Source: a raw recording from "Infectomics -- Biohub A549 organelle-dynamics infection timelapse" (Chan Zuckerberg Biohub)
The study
Live A549 human lung adenocarcinoma cells are imaged over time by light-sheet fluorescence and label-free microscopy, with or without virus, to record organelle dynamics during infection. With this marker there are 30 fields given Zika virus at MOI 5 (five wells) and 6 uninfected fields (one well).

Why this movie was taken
It is one field of that collection, not chosen for what it shows; this well received Zika virus at MOI 5. Left: fluorescence, green = G3BP1, a cytosolic protein that can gather in stress granules; magenta = pAL17, a viral infection reporter. The record does not give its design; from general knowledge, flavivirus sensors of this kind are anchored in the endoplasmic reticulum and move into the nucleus once cut by the viral protease. Right: label-free phase, one plane, same field. 55 frames, 30 min apart, from 3 h to 30 h after infection (taking the archive's time as the first frame); 0.227 µm per pixel. Fluorescence is a projection that may not span the cells' whole depth, at gamma 0.7 and fixed contrast; bright parts can saturate. Bleaching, drift and focus are uncorrected. Fields of one well may overlap.

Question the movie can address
Do the distributions of G3BP1 and the reporter, and the cells' shape and number, change over time, and do cells differ?

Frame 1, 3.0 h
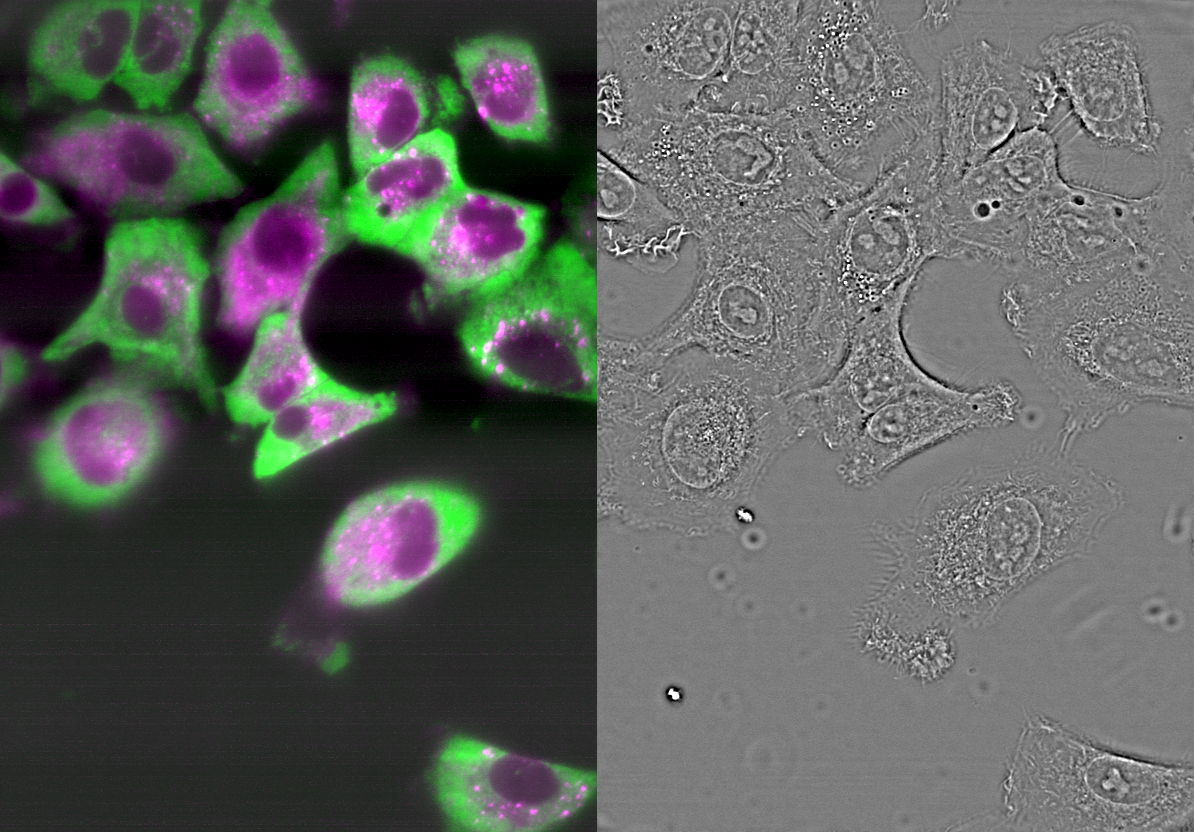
These A549 lung epithelial cells have been exposed to Zika virus for about 3 h and still look like a healthy, subconfluent sheet: flat, spread cells with intact nuclear outlines, distinct nucleoli and ruffled or fringed edges facing open substrate. G3BP1 is an RNA-binding protein that normally stays dispersed in the cytosol. When translation initiation stalls, for example after PKR senses double-stranded RNA, it can condense with untranslated mRNA into stress granules. Here it is diffuse and largely excluded from nuclei, with no clear granules, so there is no sign of a stress-granule response yet. Its level differs between neighbours, probably through unequal expression and cell thickness.

The pAL17 reporter lies mostly around the nucleus, as expected for an ER-anchored sensor, with bright puncta in many cells that may be reporter clustered in ER, Golgi or lysosomes. Nuclei are generally dimmer than this perinuclear pool; their faint signal could be out-of-focus cytoplasm or a little uncut or leaked reporter, so it is weak evidence of cleavage. In other flavivirus infections, the protease must first be translated from incoming RNA, so little cutting is expected this early. The movie can now test whether and when each cell's reporter enters the nucleus, whether G3BP1 condenses, and whether cells round up or die.

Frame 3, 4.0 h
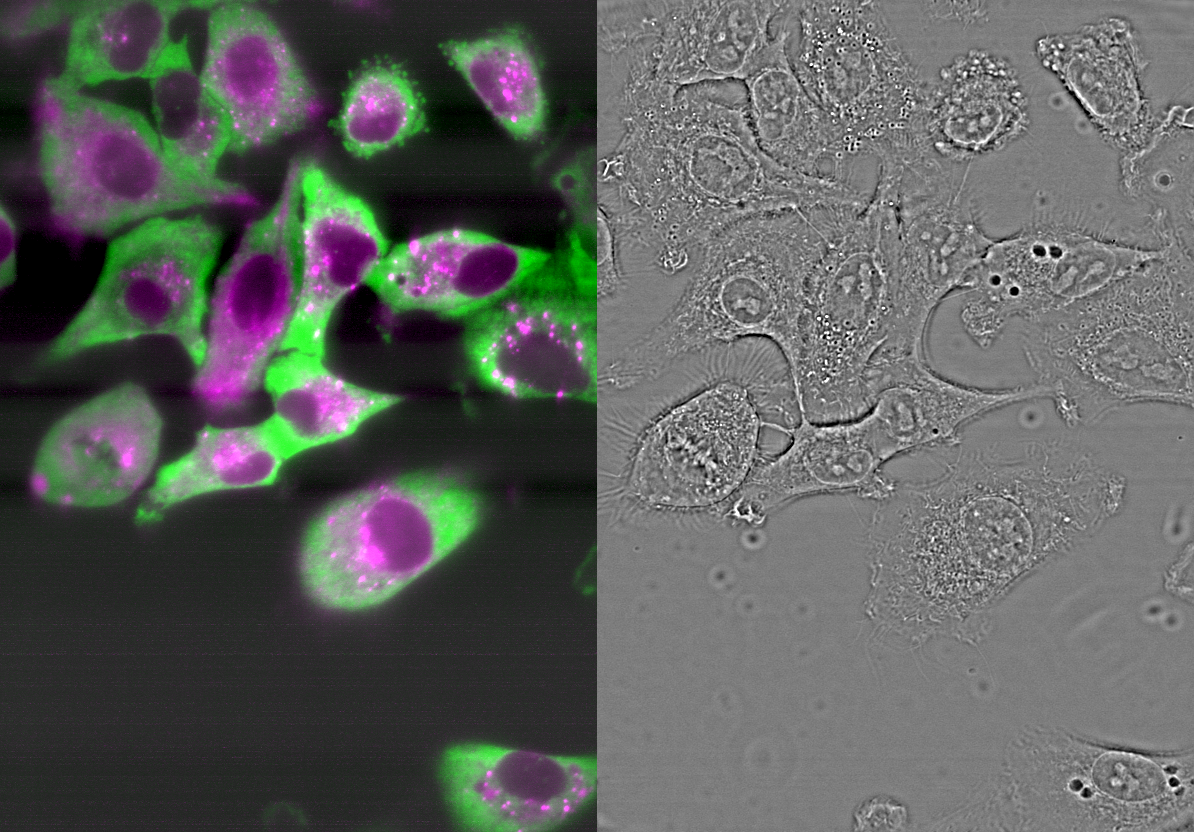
One cell has entered mitosis, and the rest of the sheet is busy moving; neither needs infection to explain it. At the left edge, a cell whose nucleus was intact at 3 h now has a chromosome plate and no nuclear outline. It has drawn in its margin, leaving radial retraction fibres. With its envelope broken down, G3BP1 and reporter signal extend into the former nuclear region, so this mixing must not be read as viral cleavage.

Around the central gap, an upper cell has elongated until it meets the pair below. A neighbour near the top has retracted by 3.5 h and remains compact with a blebbed edge. Its nucleus is still visible, so migration, stress or early death all remain possible.

Several cells carry round vacuoles that exclude both labels and change within 30 min, probably macropinosomes formed by ruffling membranes. G3BP1 stays diffuse without clear granules, and interphase nuclei show no consistent reporter gain, so a viral response is still not evident.

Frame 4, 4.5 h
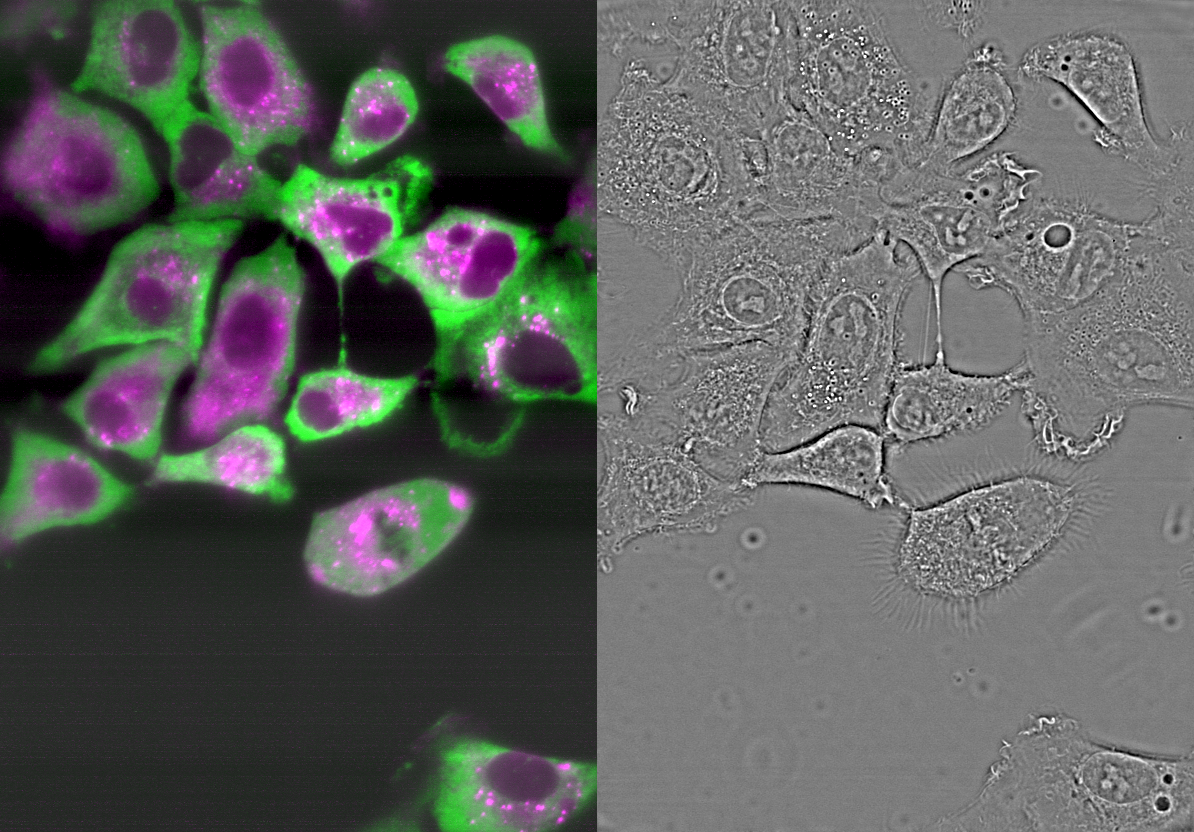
The mitotic cell at the left edge has finished dividing. Two smaller cells now occupy its place, each with a re-formed nucleus that again excludes G3BP1, so metaphase through early spreading took no more than 30 min here. Meanwhile the large isolated cell below the group has entered mitosis: its nuclear outline is gone, its margin has pulled in along retraction fibres, and a patch excluding both labels probably marks its condensed chromosomes. Both divisions show that these cells are still cycling despite virus exposure.

The compact, blebbed cell near the top has become smooth and elongated with an intact nucleus, which argues against the early death considered earlier. The upper gap cell has contracted away from the lower pair, leaving a thin G3BP1-containing tether to one of them, and has put out a ruffled edge on its other side. Its right-hand neighbour has one large vacuole instead of several small ones, probably through fusion.

G3BP1 remains diffuse, and interphase nuclei show no convincing reporter gain.

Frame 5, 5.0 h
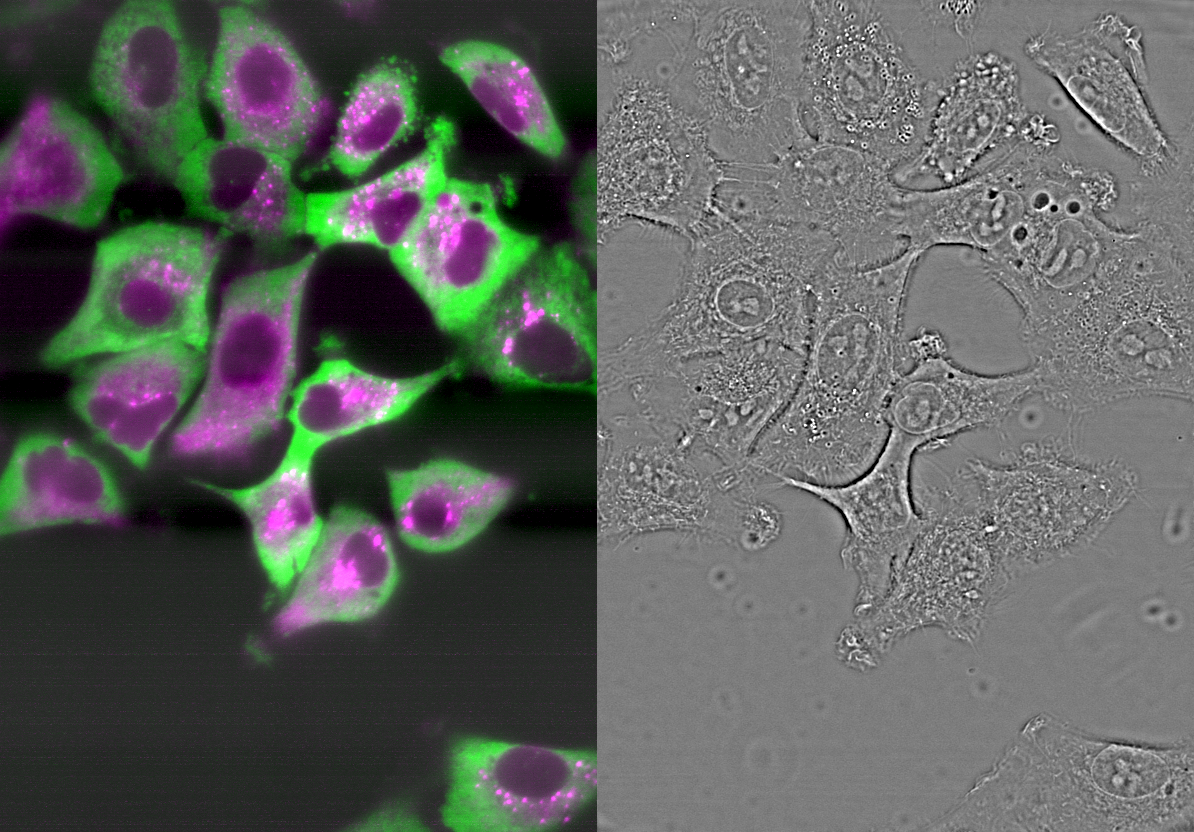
The large isolated cell has completed mitosis: two adherent daughters now occupy its place. Each has a re-formed nucleus that excludes G3BP1, with bright reporter clusters gathered beside it, so nuclear envelope and transport barriers have recovered. The daughters are already spreading with their tapered ends pointing apart, one ending in a ruffle. This second rapid division again shows that early virus exposure has not stopped cycling here.

The upper gap cell has lost its thin tether, which probably broke or was reeled in. Below, the small neighbour has moved toward the daughters, trailing a fine tail and keeping a G3BP1-rich contact with the gap's lower cell.

The compact cell near the top is fringed with blebs again around an intact nucleus, so its blebbing is reversible so far. The G3BP1 dots there lie at its margin and are probably membrane protrusions, not stress granules. Elsewhere G3BP1 stays diffuse, and no interphase nucleus clearly gains reporter.

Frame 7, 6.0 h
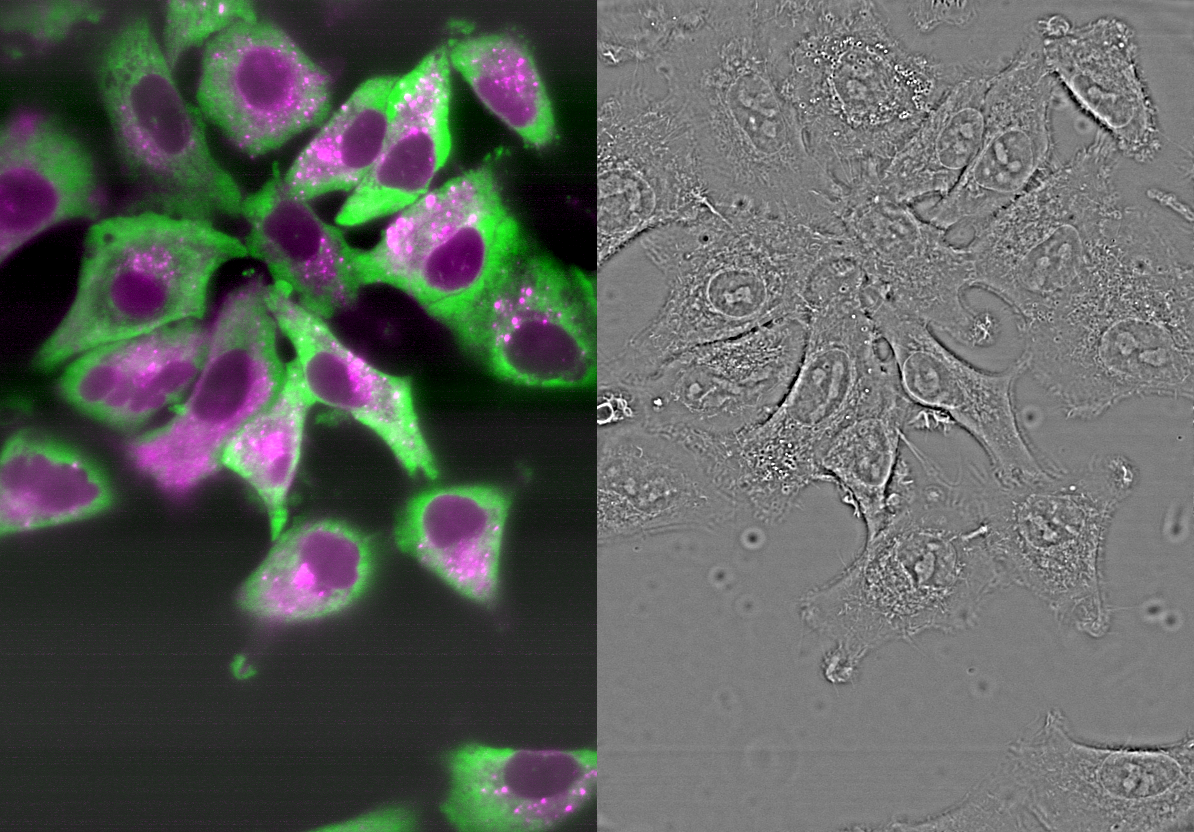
The sheet is reorganising through migration, with no evident viral response. The upper gap cell has climbed out of the gap and elongated alongside the once-blebbed cell. That cell has been smooth and spread since 5.5 h, so its blebbing has reversed again. The far upper-right cell then blebbed at 5.5 h and had partly re-extended by 6 h, which fits transient contraction better than progressive death.

A dimmer neighbour has slid into the vacated space, helping to narrow the gap. The gap's lower cell has let go on one side and repolarised diagonally, and the small neighbour has wedged in beside it. The vacuolated cell has lost its large vacuole and spread; the vacuole probably shrank or fused with the plasma membrane. Its lower G3BP1 brightness could simply reflect thinning.

The two lower daughters' nuclei have become larger and rounder, consistent with re-expansion into interphase. Their faint nuclear reporter may have been trapped as the envelope re-formed, so it is poor evidence of cleavage. G3BP1 remains diffuse, without convincing granules.

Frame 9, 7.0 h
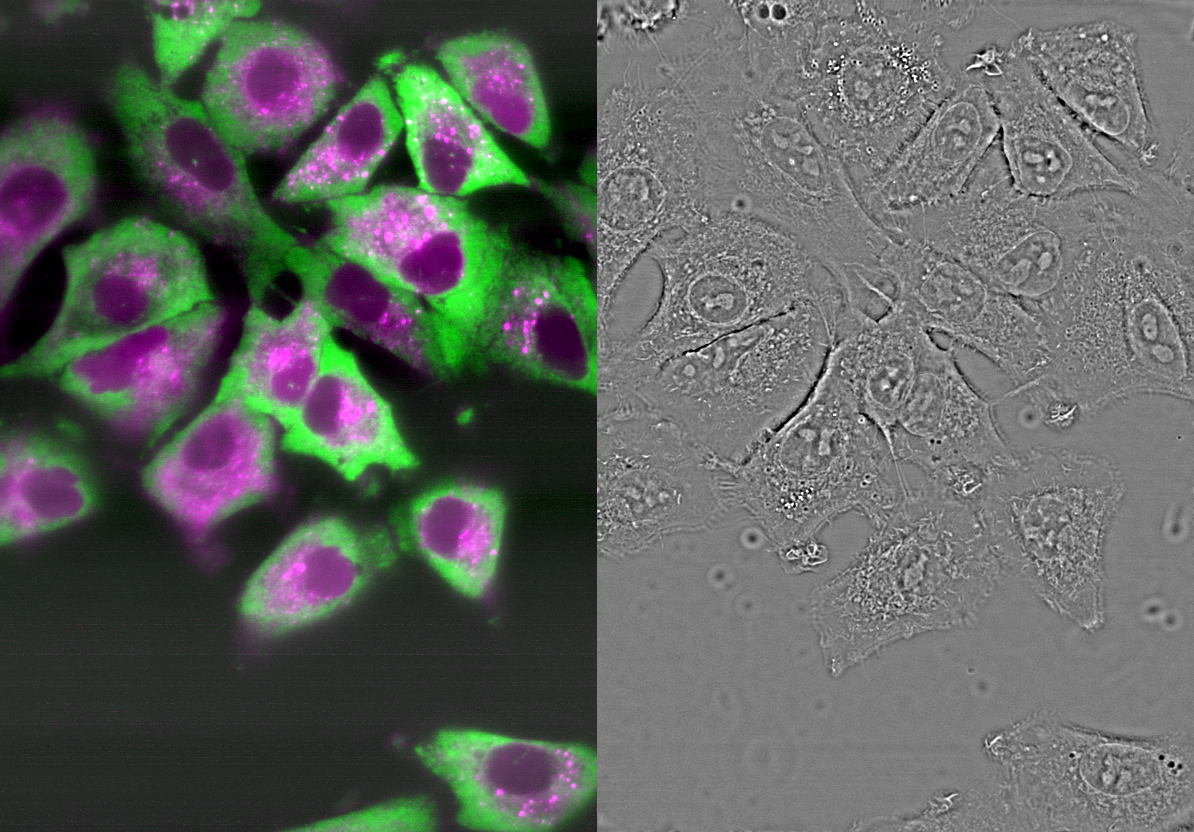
The cells keep exchanging places by crawling, still with no clear viral response. Beside the gap, the reporter-rich, G3BP1-poor cell has shortened and slid outward. Its small neighbour has moved inward past it, mostly after 6.5 h, into the space it was leaving. Next to them, the gap's lower cell pulled in its long tail by 6.5 h, then spread along a jagged edge, which is typical of losing rear adhesion and making new protrusions. The upper-left cell has stretched into the gap, so cells now surround a small opening crossed by a thin strand.

Near the top, one of the paired cells rounded and blebbed at 6.5 h, then re-extended by 7 h, again suggesting transient contractility rather than death. Its pale puncta carry reporter as well as G3BP1-channel signal, so they are more likely reporter-laden vesicles, perhaps with saturation or overlap, than stress granules. Elsewhere G3BP1 remains diffuse. The small neighbour's nucleus looks somewhat reporter-rich, but overlying cytoplasm could explain that.

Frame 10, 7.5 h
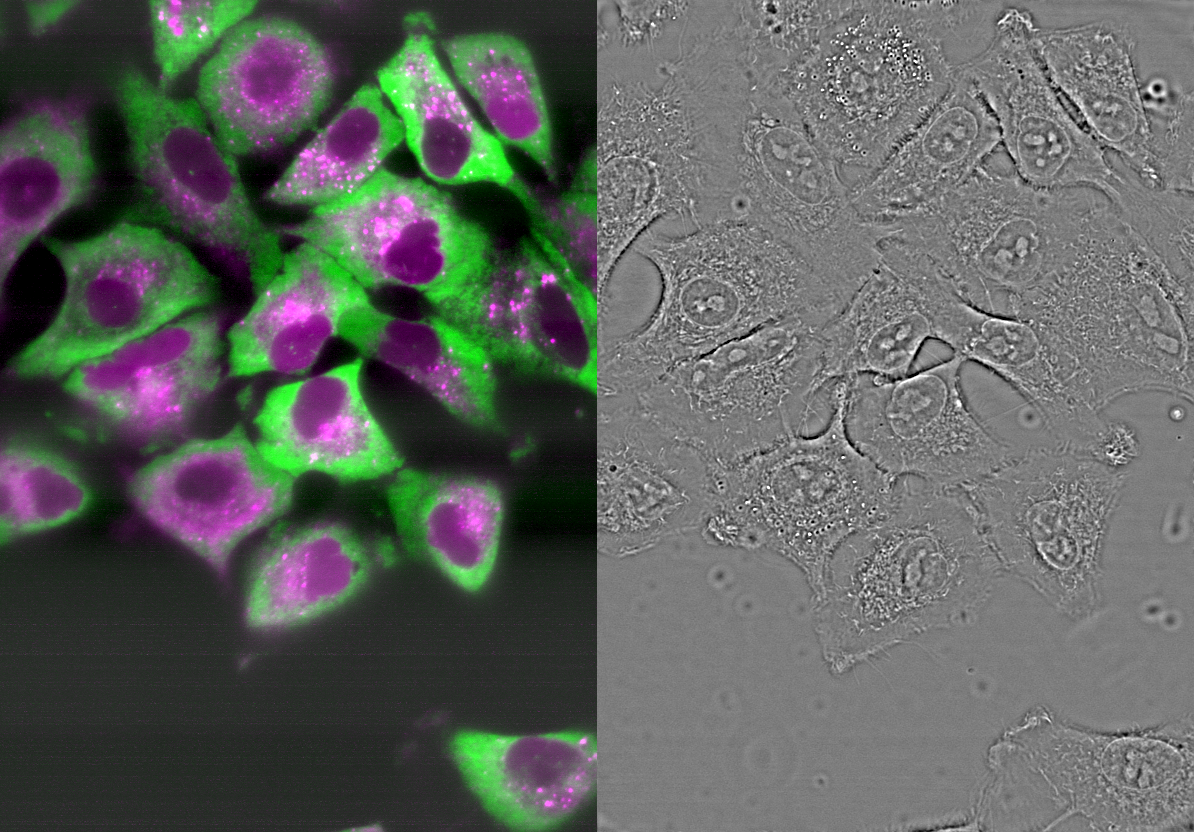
The cells have closed the small central opening by crawling and are swapping contacts as they do so. The small neighbour has spread forward into it, meeting the large cell above and covering or displacing the upper-left cell's tip. Its right-hand neighbour has drawn away from both that tip and the large cell, so a new gap opens between them, while the bright lower cell has separated from the small neighbour and smoothed much of its jagged edge. The reporter-rich cell has slid inward to touch it. Contacts that turn over within 30 min suggest weak or short-lived adhesion.

The large cell's nucleus has become more lobed on the side facing its reporter vesicles, probably pressed by crowded organelles or by changing tension. Near the top, a rounder cell shows more refractile granules around its nucleus, perhaps lipid droplets or vesicles.

The small neighbour's nucleus keeps its moderate reporter signal without clear gain, whereas the reporter-rich cell's nucleus stays dimmer than its cytoplasm. G3BP1 remains diffuse.

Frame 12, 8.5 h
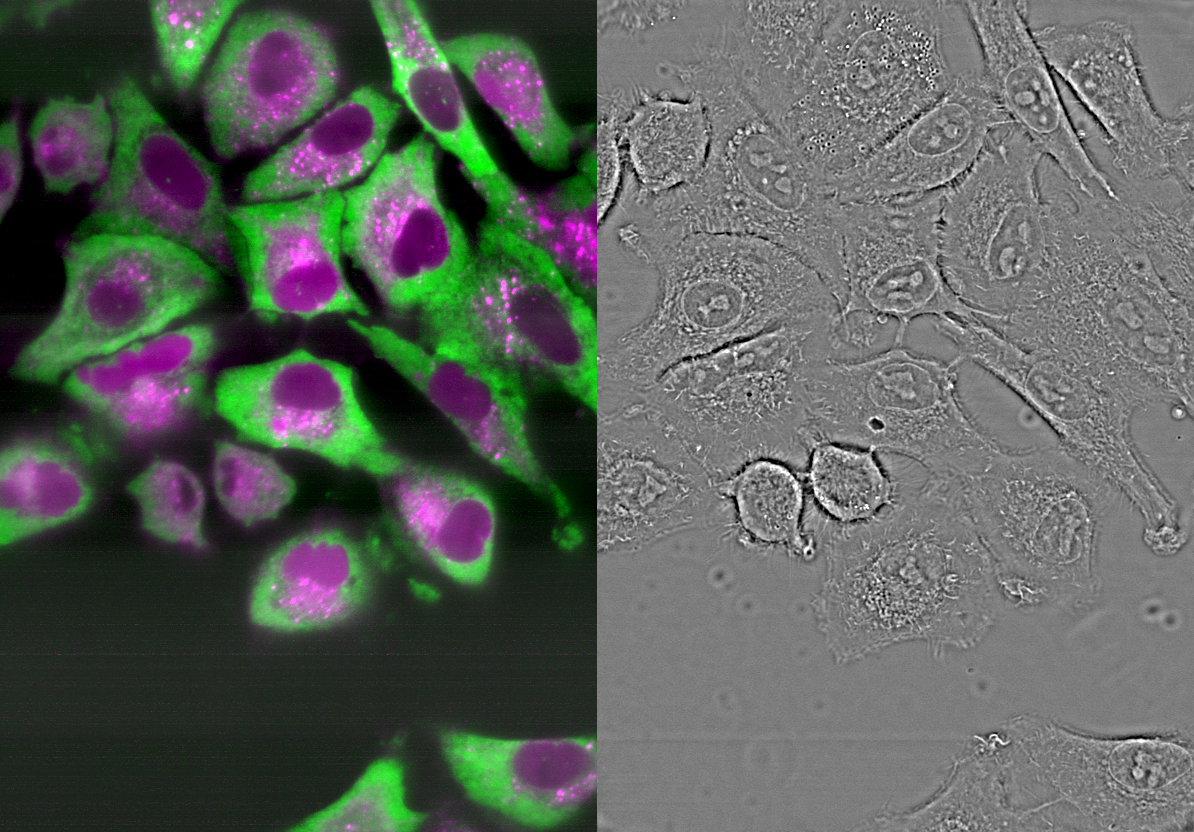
Two more cells have divided: the reporter-rich cell below the former gap and a cell at the upper left edge. Each was spread with an interphase nucleus at 7.5 h, had rounded up on retraction fibres by 8 h, and is now a pair of small, rounded cells. The lower daughters contain dark bands excluding both labels, probably still-compact chromosomes, so their mixed label distribution says nothing about viral cleavage. About 8 h of exposure has not stopped these cells cycling.

The closure noted at 7.5 h was temporary. The small neighbour has crept upward and spread, while the bright lower cell has pulled away, leaving thin strands across a reopened gap. The large cell's nucleus has lost most of its lobes, supporting reversible mechanical deformation.

Viral cleavage may be starting in two interphase cells. Nuclear reporter in the left-side cell and the lower isolated cell has climbed step by step since about 7 h, to roughly one and a half times its 6 to 6.5 h level. The climb continues although reporter fluorescence drops across the whole field at 8.5 h, which argues against a display change. The small neighbour's nucleus is moderately bright but steady, and the large cell's stays dim. Cell shape or focus could still contribute, so persistence matters. G3BP1 remains diffuse without convincing granules.

